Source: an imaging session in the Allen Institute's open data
# Inhibitory neurons in visual cortex register the changes a learning mouse ignores

This mouse was learning to lick whenever one picture replaced another, and it had learned unevenly. It reported 79% of changes to its best picture and only one of 37 changes to its worst. Yet the inhibitory neurons of its primary visual cortex responded to the arrival of that neglected picture twice as strongly as to a repeat, and within a few flashes their activity identified it almost without error.

Most of the same cells followed the animal's movements even more closely than they followed the screen. They rose with running and dropped back towards their resting level for about two seconds after a reward. Among them was a tightly linked group of about 50 upper-layer cells that cared about pictures and took little notice of running.

## The circuit and the experiment

Inhibitory interneurons are a minority of cortical cells, and they set how strongly and for how long the excitatory majority responds. Other work divides them into a few families. Parvalbumin cells fire fast and inhibit cell bodies. Somatostatin cells inhibit dendrites. VIP cells mainly inhibit other interneurons, and neurogliaform cells spread slow inhibition through the upper layers. Here all families carried the calcium indicator jGCaMP8s, with nothing to tell them apart, so every family name attached to a result below is a guess.

The recording covers one hour in one seven-month-old male, at a training stage that uses natural pictures. It holds 653 interneurons in seven planes of a column 400 µm wide, from 100 to 395 µm deep, roughly layers 2 to 4. Each was sampled 9.5 times a second. Between the cell bodies lies the inhibitory neuropil, a mesh of axons and dendrites that gives a fast, pooled measure of the local inhibitory network. Its light also contaminates the cells, so values for cells have the surrounding neuropil subtracted in full, a strict correction.

One of eight pictures flashed for 250 ms every 750 ms, with grey between, and repeated until another took its place. A prompt lick after a change earned water. The mouse reported 144 of 280 changes, with a median delay of 0.52 s, and licked to 6% of unchanged flashes. Its success fell from 64% in the first half hour to 41% in the second. It also had a habit of lunging forward on its running wheel to answer, starting about 0.2 s after the picture appeared and reaching about 21 cm/s as it licked.

## Every new picture evokes a surge, reported or not

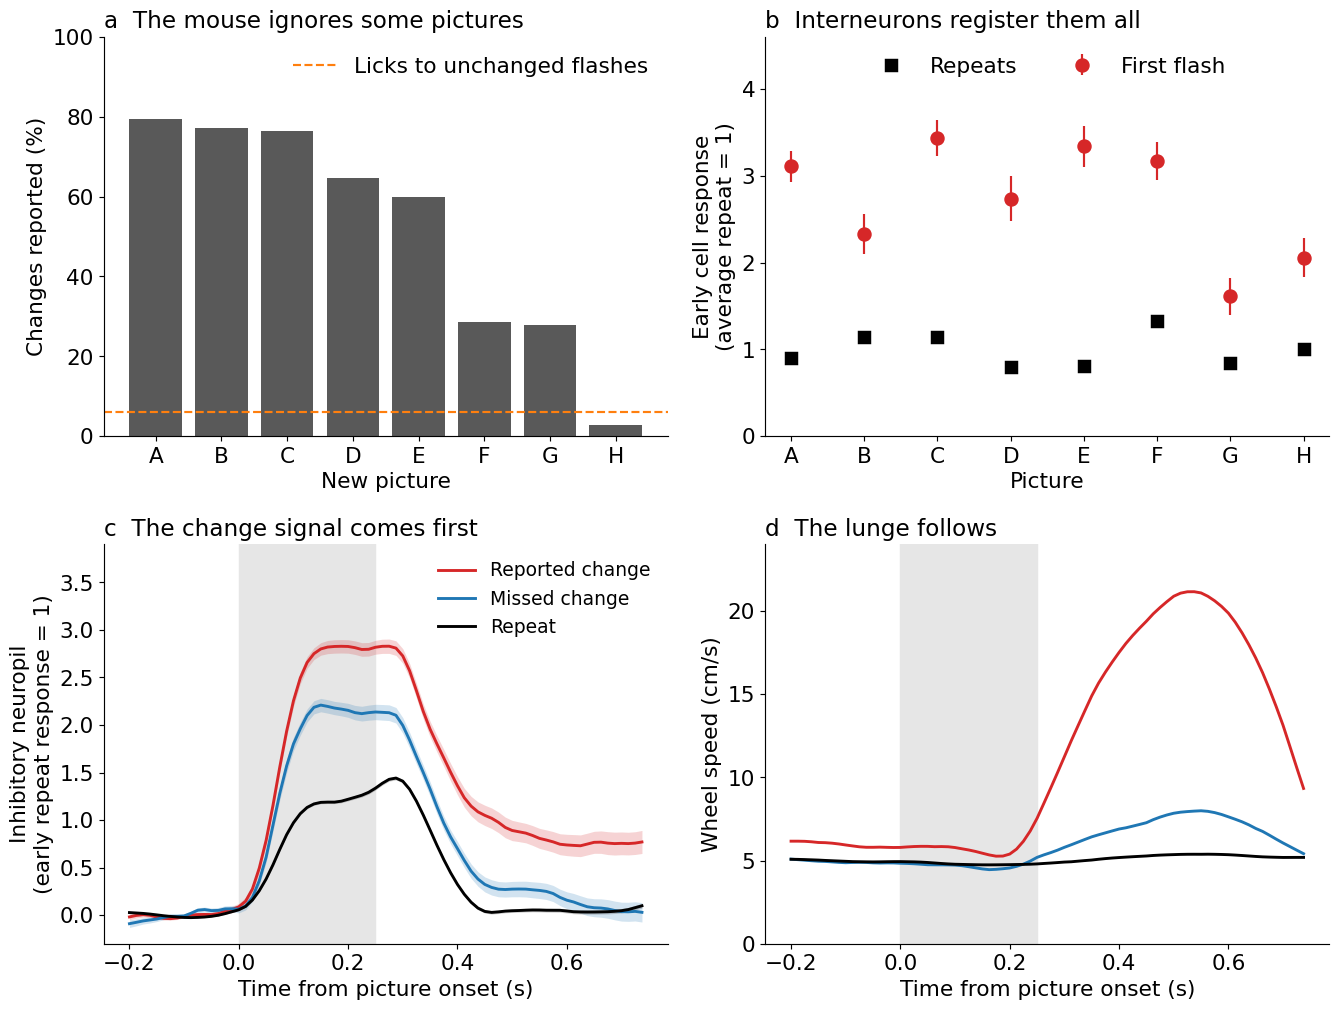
The pictures are lettered here from best to worst reported (panel a). Five were reported on 60–79% of their arrivals, F and G on 29% and 28%, and H on 3%. The same three came last in both halves of the session. The identity of the picture being replaced had no detectable effect.

The interneurons treated the pictures more evenly. Their early response, from 60 to 200 ms after onset and so ahead of the lunge, averaged 2.7 times larger for a new picture than for a repeat. A quarter of the cells showed a clear increase individually, and only one showed a decrease. The surge needed no action: it was still 2.1-fold on 84 missed changes with no lunge. By the second flash it had gone.

All eight pictures evoked it (panel b). Picture H drove 2.1 times the average repeat response. Picture F, missed on most trials, drove as much as the best-reported picture, 3.2 against 3.1, although its repeats were also the strongest. A weaker change signal may still explain part of the bias. Measured against their own repeats, F, G and H each roughly doubled the response, whereas four of the five well-reported pictures tripled it or more. Eight pictures are too few to establish or exclude a link between surge and success (correlation 0.54, p = 0.16).

The probable mechanism is adaptation. Inputs carrying the repeated picture weaken, and a new picture arrives through rested ones. Trained mice also find some transitions in this task easier than their reverse, and a model with depressing synapses partly reproduces that (Hu et al., 2021, PLoS Computational Biology). A guess for this mouse is that later circuits had learned to act on some patterns of visual activity and not yet on others.

Reported changes did evoke more than missed ones, 3.1 against 2.3 times a repeat, and the neuropil showed the same ordering (panel c). About two thirds of the cells' difference survived allowance for picture, running and time in the session. It need not mean that the mouse saw better on those trials, even though it precedes the lunge (panel d). When the mouse set off during a grey gap, the neuropil rose by about half a flash response in the 150 ms before the wheel turned (25 starts). That is enough to account for the neuropil's difference between reported and missed changes. Preparation to move, or a movement too small to turn the wheel, may reach visual cortex before the lunge shows.

## Nine cells in ten distinguish the pictures

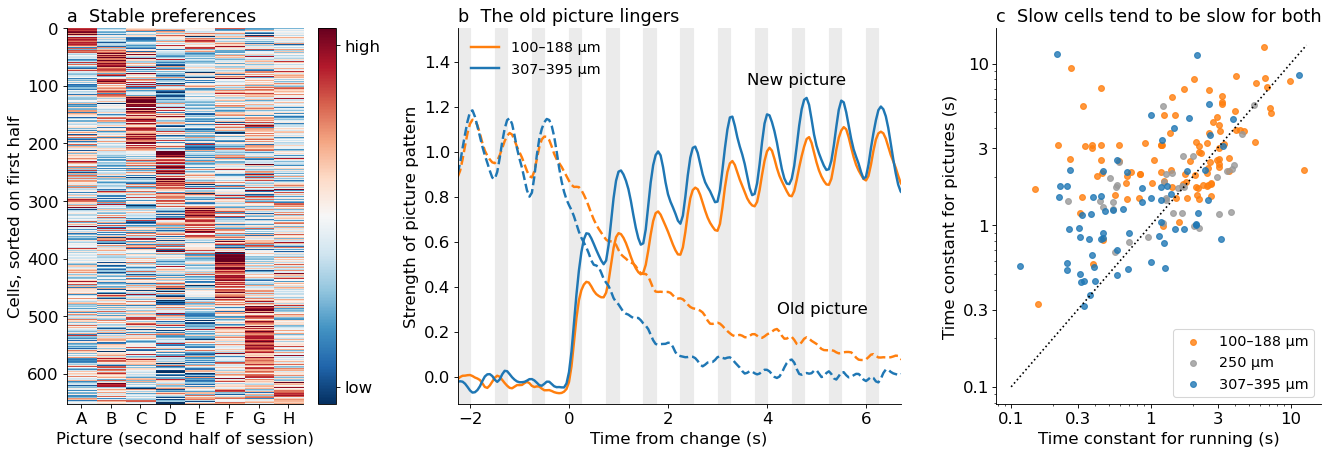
The activity of 91% of the interneurons depended on which picture was being shown, where shuffled picture labels would pass 1%. The figure was 86% when cells also had to pass under a milder neuropil correction and with the population's shared state taken out. Preferences lasted the hour (panel a): a typical selective cell's profile across the eight pictures correlated at 0.83 between the two halves.

Once a picture had been repeated three times, the population's activity at a held-out flash identified it 97% of the time, against one in eight by chance. For the neglected picture H the figure was 96%. This accuracy draws on calcium left by earlier flashes, since the grey gap just beforehand already gave 86%.

The very first flash, on which the mouse had to decide, was less even. The shift in activity it caused identified pictures A to F on 85–97% of arrivals, but G on only 53% and H on 62% (23 of 37). H also had the least distinctive pattern. Even so, the cells named it far more often than the mouse reported it.

Preferences formed almost no map. Cells in different planes lying within 50 µm of the same vertical line were barely more alike than cells over 300 µm apart (profile correlations of 0.04 and 0.03). Interneurons are generally thought to pool the excitatory cells around them, and natural images are known to be coded by most of them (Bugeon et al., 2022, Nature). The lack of resemblance here suggests that each cell weights that local pool in its own way.

Fewer cells, 57%, rose measurably with the average flash, although the milder correction gives 92%. Of the 262 cells with no net flash response, 218 still held different levels for different pictures. Only 44 cells, 7% of the total, showed no visual response of any kind. They were about a third as bright as the rest, so many may simply have been too dim to judge, and 20 of them followed running.

Anticipation was scarce. Only about 20 cells were suppressed by the flash, and a similar number ramped up during the grey gap. In trained mice, many VIP cells ramp between familiar pictures and are suppressed by them, whereas novel pictures excite them (Garrett et al., 2020, eLife). This circuit looks closer to the novel condition. That would fit an early stage of training, but the mouse's previous exposure to these pictures is unknown, and slow calcium signals could hide a ramp.

## Calcium in upper cells holds the old picture for seconds

The pattern belonging to a picture outlasted the picture (panel b above). In cells at 100–188 µm it faded with a time constant of 2.5 s, and in cells at 307–395 µm with one of 1.2 s. The values were nearly identical after missed changes, so reward does not produce the trace. The new pattern built up correspondingly slowly, reaching 36% of its settled strength on the first flash in upper cells and 53% in deep cells. On over half of changes, the population as a whole still resembled the old picture most during that first flash.

This looks like the memory the task requires, but the evidence favours a plainer account. Cells that were slow for pictures also tended to be slow for running (panel c; rank correlation 0.49 across 206 cells). Upper cells followed running with a median time constant of 1.8 s and deep cells with 0.6 s. The neuropil, by contrast, followed it within about 0.2 s at every depth.

A delay that applies to unrelated inputs and is prominent in cell bodies probably belongs to the cell. Slow clearance of calcium, differing between families, is the likeliest cause, although prolonged firing cannot be excluded. The depth gradient was also imperfect: cells at 307 µm lost the old picture fastest, at 1.0 s, and those in the deepest plane were slow again, at over 2 s.

## Most cells share a state that running reveals

Running raised the activity of 78% of the interneurons and lowered it in 4%, counting cells that did so under both neuropil corrections. Movement explained more than pictures did in 69% of cells. In the median cell it accounted for about 6% of the variance of a noisy signal, against about 3% for pictures. The strongest fluctuation shared across the population held 15% of all variance, thirty times the chance level, and tracked smoothed wheel speed with a correlation of 0.82. This agrees with earlier work showing that locomotion excites VIP, somatostatin and parvalbumin cells alike during visual stimulation (Pakan et al., 2016, eLife).

The shared fluctuation continued when the wheel was still, and it involved many of the same cells. A cell's part in it at rest correlated at 0.72 with its coupling to running, or 0.5 after allowing for how clean its signal was. Running is therefore probably one outward sign of an internal state, plausibly arousal carried by acetylcholine or noradrenaline. Pupil size was not available to confirm this.

Nor did the network need the screen. During 16 s of plain grey at the end of the session, with the mouse still, the cells stayed about as active as they had been at rest during the last flashes. The neuropil swung over a range about 2.5 times the size of the average flash response in that resting state. Cells with larger flash responses joined these swings more strongly (rank correlation 0.37). The stretch is brief and came when resting swings were at their largest, but it suggests that spontaneous and visual drive reach the interneurons partly through the same connections.

## A group of upper cells follows pictures more than running

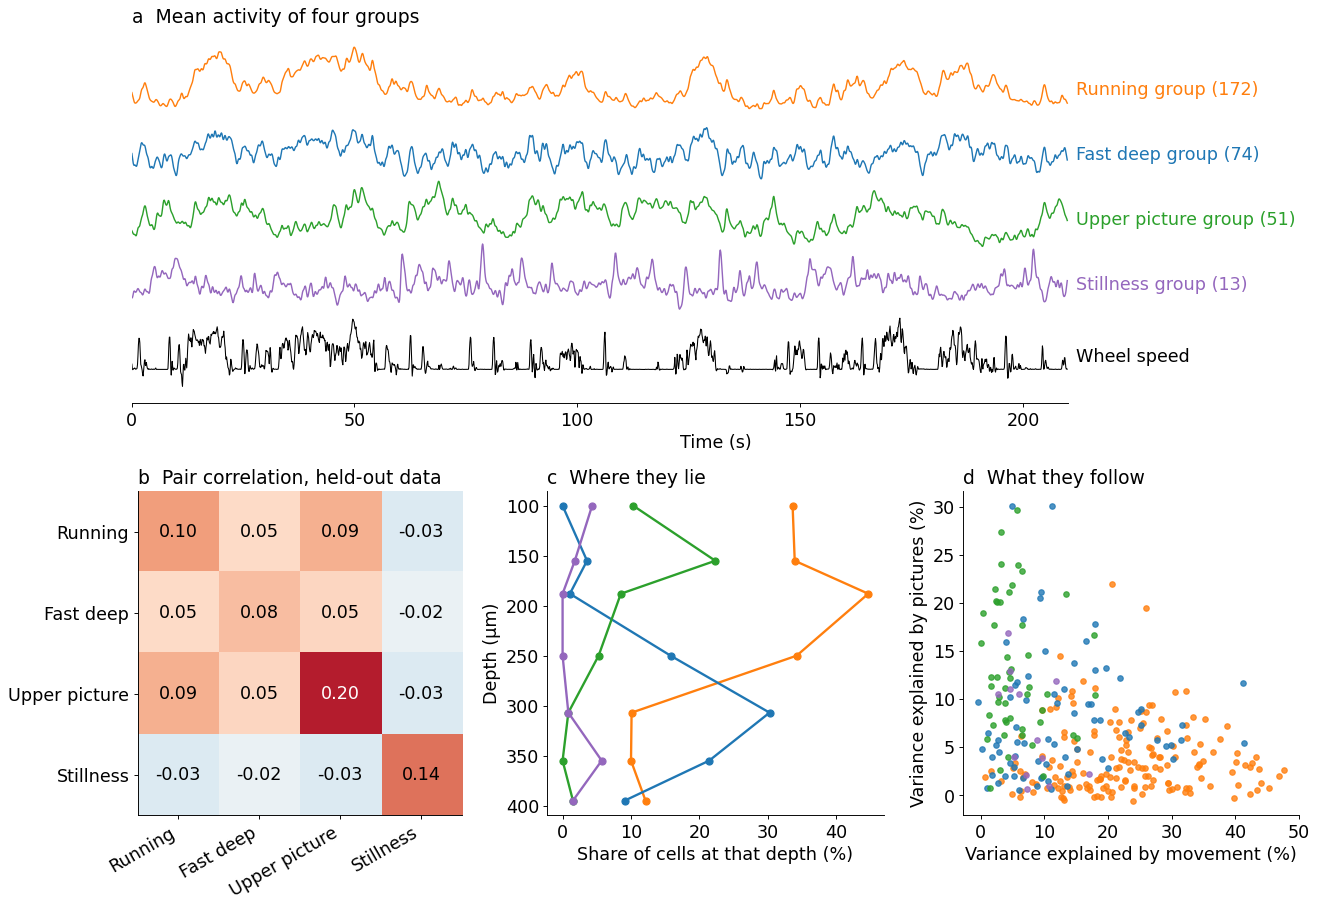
Once the effects of pictures and behaviour are set aside, two interneurons in different planes correlated at only 0.025 on average. About half the cells, however, shared enough activity to sort into groups, though without sharp borders. The groups were defined on half of the recording, and the pair correlations quoted come from the other half. The four clearest are shown.

The largest, 172 cells mostly at 250 µm or above, followed running slowly and faithfully. Its mean activity correlated with smoothed speed at 0.81. It is probably a mixture that includes many VIP cells. A second group of 74 lay almost entirely at 250 µm or deeper. Its cells followed movement within about 0.4 s and had flash responses three times those of the running group, relative to their own variability. Depth, speed and strong visual drive suggest parvalbumin cells. A small group of 13 favoured stillness and moved weakly against all the others.

The surprise was a group of 51 cells, 45 of them at 100–188 µm, which made up over a fifth of the cells at 155 µm. They lay among the running cells but reversed their priorities. Pictures explained a median 11% of their variance and movement 4%, against 3% and 22% in the running group. Their mean activity correlated with speed at only 0.1–0.2.

These cells rose and fell together over a few seconds. Their pair correlation was 0.20, twice that of other upper cells with equally clean signals. They also correlated with the running group, at 0.09 (panel b), but removing that shared part cut their own link by only about a fifth. The link held when the mouse was still (0.22) and between cells with dissimilar picture preferences (0.15). It weakened with distance, from 0.25 within 100 µm to 0.14 beyond 250 µm. Brain movement is an unlikely source, since it should dim some cells as it brightens others, and only three cells in the whole column moved clearly against the group. The group's level just before a change did not predict whether the mouse would report it.

A single family with a common input or electrical coupling would behave this way, and neurogliaform cells are one candidate. Eye movements, not measured here, might also contribute. Molecular subtypes of interneuron are known to differ systematically in how they follow brain state (Bugeon et al., 2022), so identifying these cells would test the guess directly.

## Reward is followed by a lull in interneuron activity

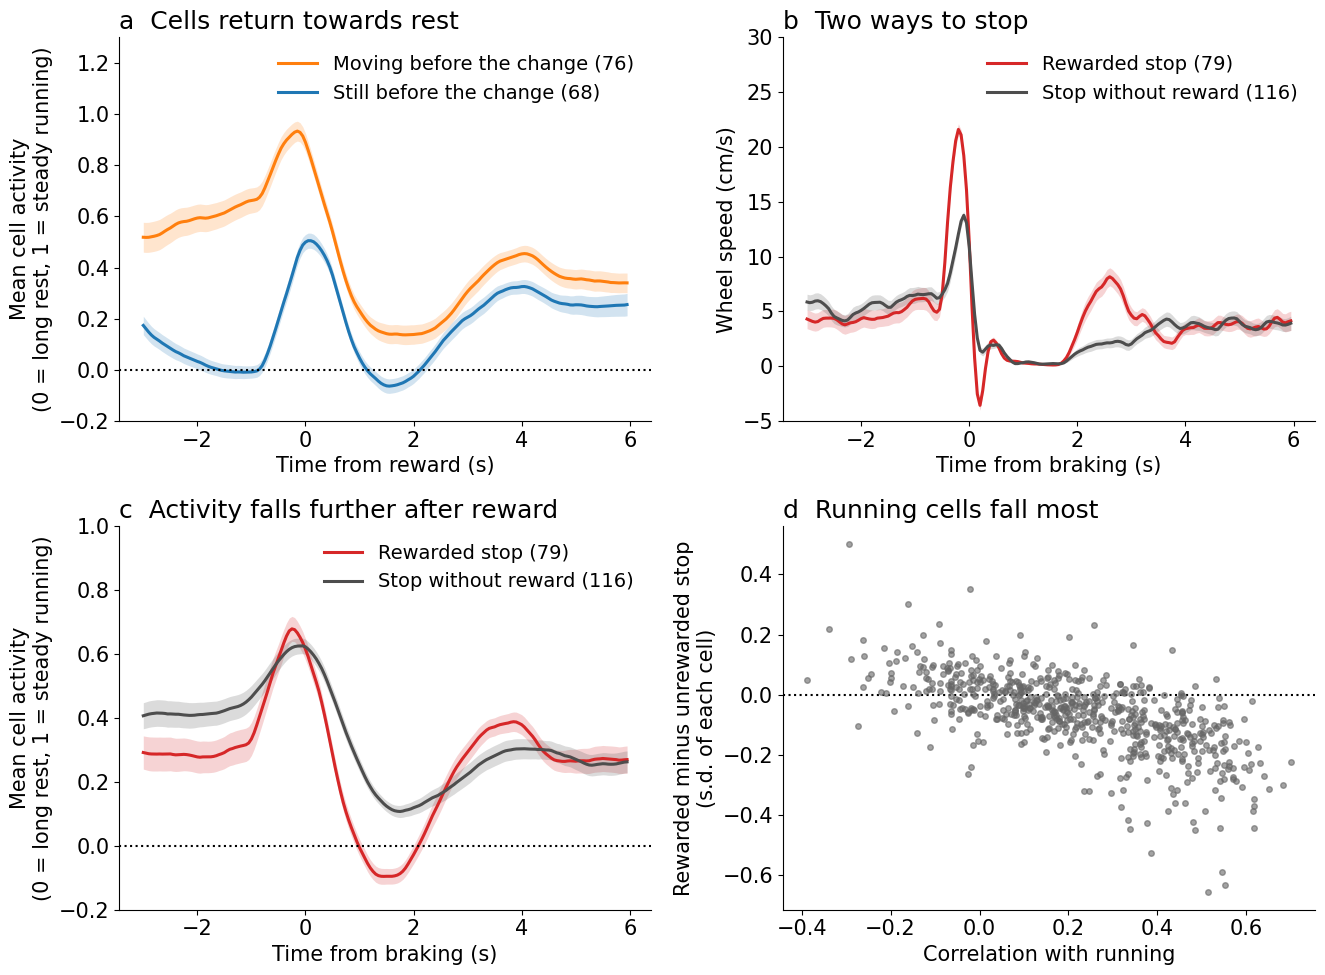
After a reward the mouse typically licked about twice, paused for about two seconds, and then moved and licked again. Between 1 and 2.5 s after the water arrived, 46% of the interneurons fell below their level before the change, and 2% rose. The milder neuropil correction gave 70% and 1%. No such fall followed missed changes.

The fall was largely a return towards rest, and it depended on what the mouse had been doing (panel a). On the 76 occasions when it had been moving before the change, 56% of cells fell. On the 68 when it had been still, only 6% did: the population rose with the change and the lunge, and then settled where it had started.

Stopping does not explain all of it, however (panels b and c). On a scale where long rest is 0 and steady running is 1, the population stood at 0.15 one to two seconds after an ordinary stop. At the same delay after a rewarded lunge and stop it stood at −0.06, a little below long rest. Ordinary stops began from a higher level, but a gap of 0.17 ± 0.03 remained after allowing for earlier activity and speed. The 24 stops that followed an unrewarded lick looked like ordinary stops, so licking alone did not bring the extra fall.

That extra fall was clear in a fifth of the cells, and it was largest in those that running excited most (panel d; rank correlation −0.66), even after allowing for their brightness. Cells that favoured stillness were spared. The lull therefore looks like a brisk withdrawal of the same drive that running supplies, perhaps as the animal turns from watching to swallowing. The recording cannot separate the value of the water from the act of consuming it, and changes in blood flow may add to the dimming.

A widespread burst might have been expected, because reward activates most VIP cells across the cortex of mice learning an auditory task, though more slowly in visual cortex (Szadai et al., 2022, eLife). Here, in the first second, only about 20 cells were more active after a rewarded lick than after an unrewarded one, while about 100 were less active. Any reward burst in this column was confined to a few cells or hidden by the lunge and the stop.

## What the session adds up to

In this one mouse, the inhibitory network of visual cortex carried three signals at once: a brief surge when the picture changed, a stable pattern naming the picture, and a large shared fluctuation tied to the animal's state. The first two were present for pictures the mouse seldom or almost never acted on, although they were weaker for the two it reported least. Part of what this animal still had to learn therefore probably lay in using information that its visual cortex already held. That is an inference from correlated activity in one small column, whose excitatory neurons went unseen.

